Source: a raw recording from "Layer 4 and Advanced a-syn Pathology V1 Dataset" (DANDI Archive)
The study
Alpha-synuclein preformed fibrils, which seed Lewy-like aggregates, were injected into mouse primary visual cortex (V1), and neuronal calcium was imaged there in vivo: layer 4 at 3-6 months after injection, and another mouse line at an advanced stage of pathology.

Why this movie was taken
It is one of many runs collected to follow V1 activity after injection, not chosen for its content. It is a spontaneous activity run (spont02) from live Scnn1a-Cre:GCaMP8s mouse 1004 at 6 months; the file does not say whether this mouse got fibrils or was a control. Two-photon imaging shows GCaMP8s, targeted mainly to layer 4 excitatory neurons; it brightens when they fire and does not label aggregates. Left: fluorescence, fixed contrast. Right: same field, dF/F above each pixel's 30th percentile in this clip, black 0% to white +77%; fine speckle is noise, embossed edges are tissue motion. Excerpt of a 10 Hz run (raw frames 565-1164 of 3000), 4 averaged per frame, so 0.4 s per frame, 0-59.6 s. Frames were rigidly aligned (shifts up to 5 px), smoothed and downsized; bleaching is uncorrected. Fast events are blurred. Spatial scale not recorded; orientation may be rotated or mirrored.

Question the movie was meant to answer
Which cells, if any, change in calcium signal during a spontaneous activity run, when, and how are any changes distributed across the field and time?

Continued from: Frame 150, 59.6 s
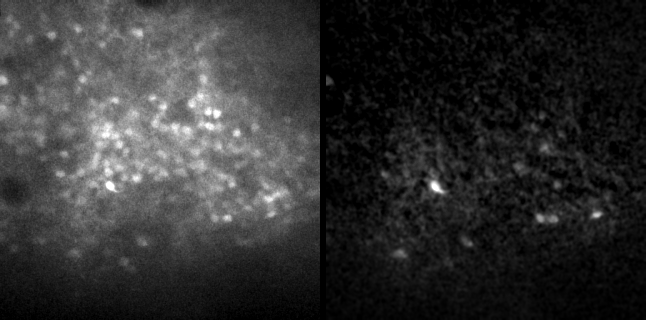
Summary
V1 excitatory neurons, mainly in layer 4, fire sparsely. Spikes admit calcium, GCaMP8s brightens, and the signal fades as calcium is cleared. Most somata stay near baseline while activity passes among small sets: about four cells at a time, and at most ten, stand more than 30% above a baseline corrected for field brightness.

One soma dominates at 0.0 s. A local group then overlaps from about 8.4 to 14.8 s, and its cells wind down separately by 18.8 s. A soma below it switches on at 12.0 s and stays raised for some 13 s. That soma and an edge neuron carry most activity at 24.0 s. After near-silence at 25.6 s, an edge cluster is recruited at 27.6 s, followed by central and near-edge neurons to 32.4 s, while the soma below the group fires again at 31-39 and 41-43 s. A tight trio is strong at 46.8 s and breaks up by 53.2 s. A lower-field neuron becomes highly active at 49.2 s, its neighbour joins by 54.4 s, and both remain raised at 59.6 s, when the lower cell of the early group fires strongly again.

Diffuse signal repeatedly rises and collapses, but by a similar proportion inside the probable vessel and in the sparsely labelled margin. It is therefore not good evidence of neuropil input; brightness, focus and movement probably dominate. Common input or local excitation could recruit neighbours.

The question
The movie answers this partly. A small minority of neurons clearly changes, at staggered times and often in local clusters, for under a second to more than ten seconds. The strongest evidence is single somata or groups well above a low background: 24.0, 32.4, 46.8, 50.0 and 59.6 s. No population-wide somatic burst is convincing. Field-wide rises, such as 42.4 s, are mostly diffuse, and 7.6, 42.8, 46.4 and 58.0 s are compromised by movement or defocus. Spike counts, brief events and causal order cannot be resolved. Without treatment identity, an aggregate marker or a treated-versus-control comparison, nothing here can be assigned to alpha-synuclein.

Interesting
1. The same cells and some neighbours recur as partners. The soma dominant at 0.0 s returns in the central pair at 30-34 s and the trio at 46.8 s, each time with the same partner. Both right-hand cells of the early group return near 52-53 s, and the lower one again at 59.6 s. This could be a recurring assembly or shared tuning. Confidence is high on identity, low on mechanism. Track cells across all 3000 raw frames, compare correlations with shuffled data, then stimulate single cells holographically.

2. Diffuse signal can collapse within 0.4 s while somata stay active (32.4, 46.8 s). The vessel loses about 18% of its light in both, and similar collapses are at least as common in two other runs from this mouse and occur in a run from another mouse. A shared optical or motion effect is the likelier reading; axial movement is a known problem in behaving animals (PMC7318612). Confidence is moderate. Regional excesses, such as the band at 27.6 s or the far side at 58.0 s, are better candidates for neuropil input. Record pupil, running and a calcium-independent red marker.

3. Some neurons hold calcium high for seconds, such as the soma below the early group and the lower-field cell from 49.2 s. Repeated spiking is likely; hyperexcitability or slow calcium clearance is possible. Confidence is high on persistence, low on cause. Make targeted electrical recordings and compare fibril-injected with control mice.

